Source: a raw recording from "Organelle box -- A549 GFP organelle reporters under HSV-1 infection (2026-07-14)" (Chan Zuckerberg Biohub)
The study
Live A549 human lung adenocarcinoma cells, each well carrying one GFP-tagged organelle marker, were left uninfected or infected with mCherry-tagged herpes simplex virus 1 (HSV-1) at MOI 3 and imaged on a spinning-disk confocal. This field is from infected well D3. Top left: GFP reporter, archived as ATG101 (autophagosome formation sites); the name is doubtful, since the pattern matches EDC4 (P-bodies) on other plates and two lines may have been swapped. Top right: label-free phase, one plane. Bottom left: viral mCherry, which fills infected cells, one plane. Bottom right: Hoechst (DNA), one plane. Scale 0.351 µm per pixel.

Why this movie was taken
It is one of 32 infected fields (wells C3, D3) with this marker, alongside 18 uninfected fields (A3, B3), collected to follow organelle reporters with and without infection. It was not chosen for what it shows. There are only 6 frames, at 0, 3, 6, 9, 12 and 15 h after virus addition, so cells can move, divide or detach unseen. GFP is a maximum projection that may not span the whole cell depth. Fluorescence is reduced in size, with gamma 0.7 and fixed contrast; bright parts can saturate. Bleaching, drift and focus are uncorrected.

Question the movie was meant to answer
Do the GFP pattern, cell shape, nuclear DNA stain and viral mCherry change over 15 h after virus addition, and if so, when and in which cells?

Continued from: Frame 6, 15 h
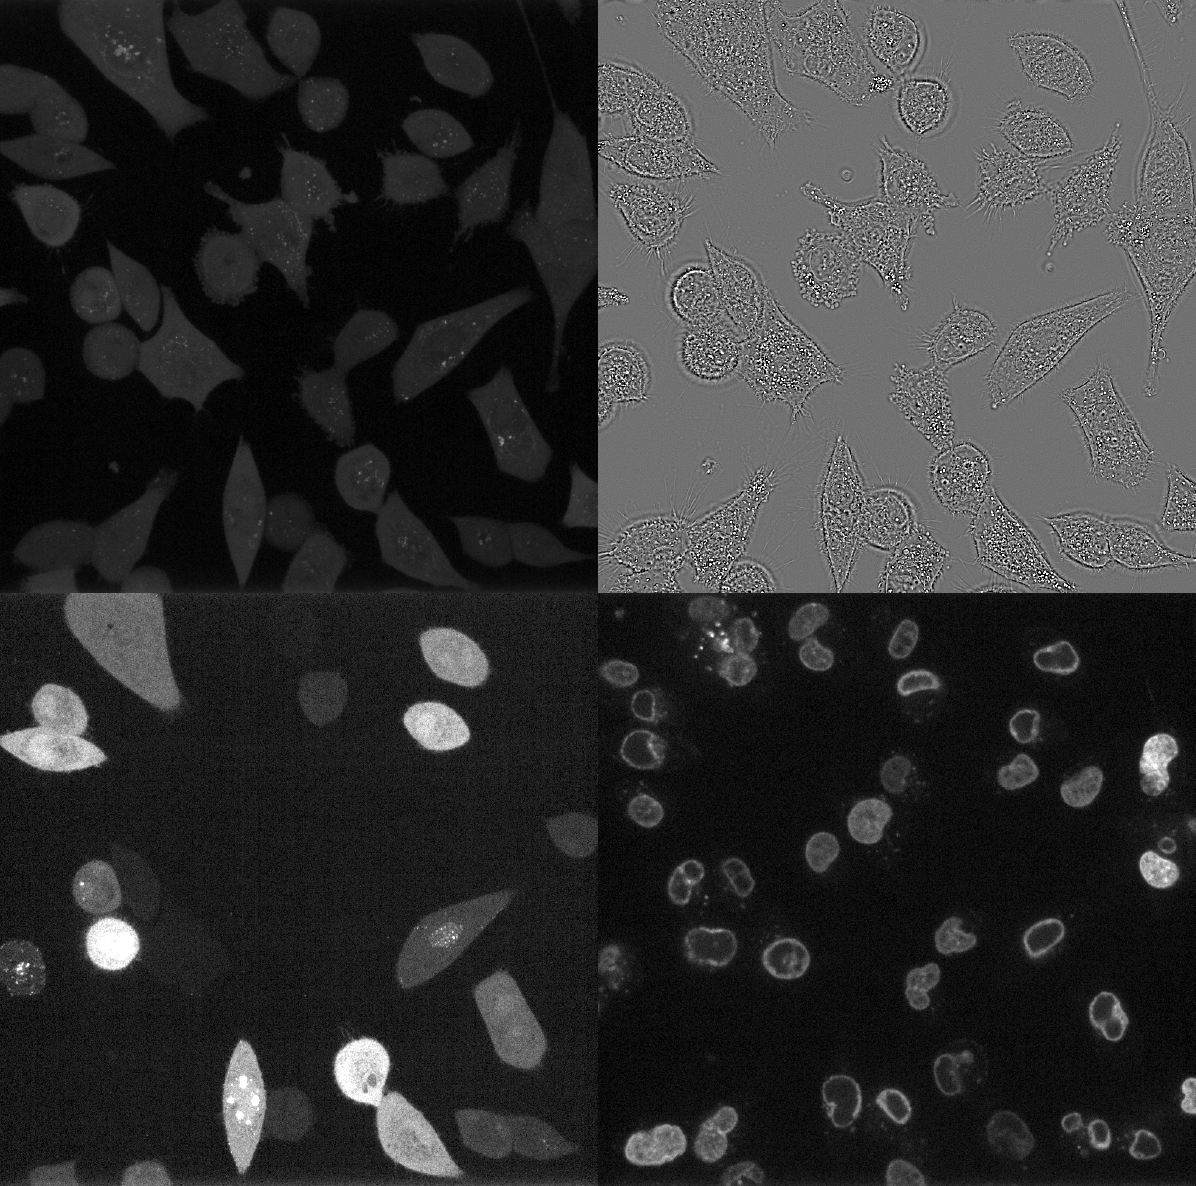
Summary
HSV-1 takes over the host nucleus. In other work, chromatin moves to the nuclear periphery as viral replication compartments enlarge [PMC6832731]. Here no cell expressed detectable mCherry at 0 or 3 h, although some had already rounded by 3 h. Reporter appeared in five cells at 6 h, then brightened and spread to about 23 of 39 by 15 h. In several cells the nucleus hollowed before mCherry became detectable or as it did so, consistent with early replication compartments. Some positive nuclei gained mCherry foci from 9 h on. The connected patches opened into separate cells, including mCherry-negative ones: cell cover fell from about 69% to 43%, while four uninfected fields filled in to 80–90%. Individual cells rounded and spread again. GFP puncta persisted in many positive cells but changed in number, size or position. Diffuse GFP fell by about 45%, in positive and negative cells alike, but stayed within about 15% of its start in uninfected fields under the same imaging, so bleaching alone is unlikely. Virus-driven host shutoff, which degrades host mRNA and lowers transcription [PMC7925104], is a candidate. Unequal entry, delayed expression, abortive infection or host resistance could explain the asynchrony.

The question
The movie answers it for most readouts when set beside uninfected fields. Viral mCherry clearly changes: absent at 3 h, present at 6 h, widespread but uneven by 15 h. Hoechst also changes clearly, from filled nuclei to chromatin rims, in some cells at 6 h and many positive cells at 9–15 h; such nuclei are almost absent from uninfected fields. Cell shape changes from 3 h: the population contracts where uninfected cells spread, so contraction goes with virus exposure, although single cells round without detectable reporter and can reverse. Diffuse GFP falls only in infected wells. GFP puncta give the weakest answer: they also fade in uninfected cells, and the larger puncta at 12 h appear in one positive cell without a shared response. The marker's doubtful identity and the few fields compared limit attribution.

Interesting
1. Chromatin can hollow before reporter is clear: by 6 h in the elongated cell beside the gap, whose mCherry came at 9 h; in the central spread cell both appear at 15 h. Hoechst might flag infection early. I am fairly confident of the order in the elongated cell, but the large upper cell is positive with fairly filled nuclei, and may have fused with neighbours. Frequent imaging with ICP8 or viral-DNA labelling would test it.

2. mCherry forms a few large foci in the spindle cell but fine speckles in the elongated cell, while other bright cells look diffuse. These could be stages of replication or assembly, or different responses. The patterns are clear and their meaning is uncertain. Identifying the tagged protein and co-staining ICP8 and capsid would help.

3. mCherry-negative cells in the infected field also contract and lose diffuse GFP. They may be infected but silent, or responding to infected neighbours or the inoculum. The change against uninfected fields is clear; the cause is not. Staining for ICP4 at 15 h, with UV-inactivated virus as a control, would separate these.

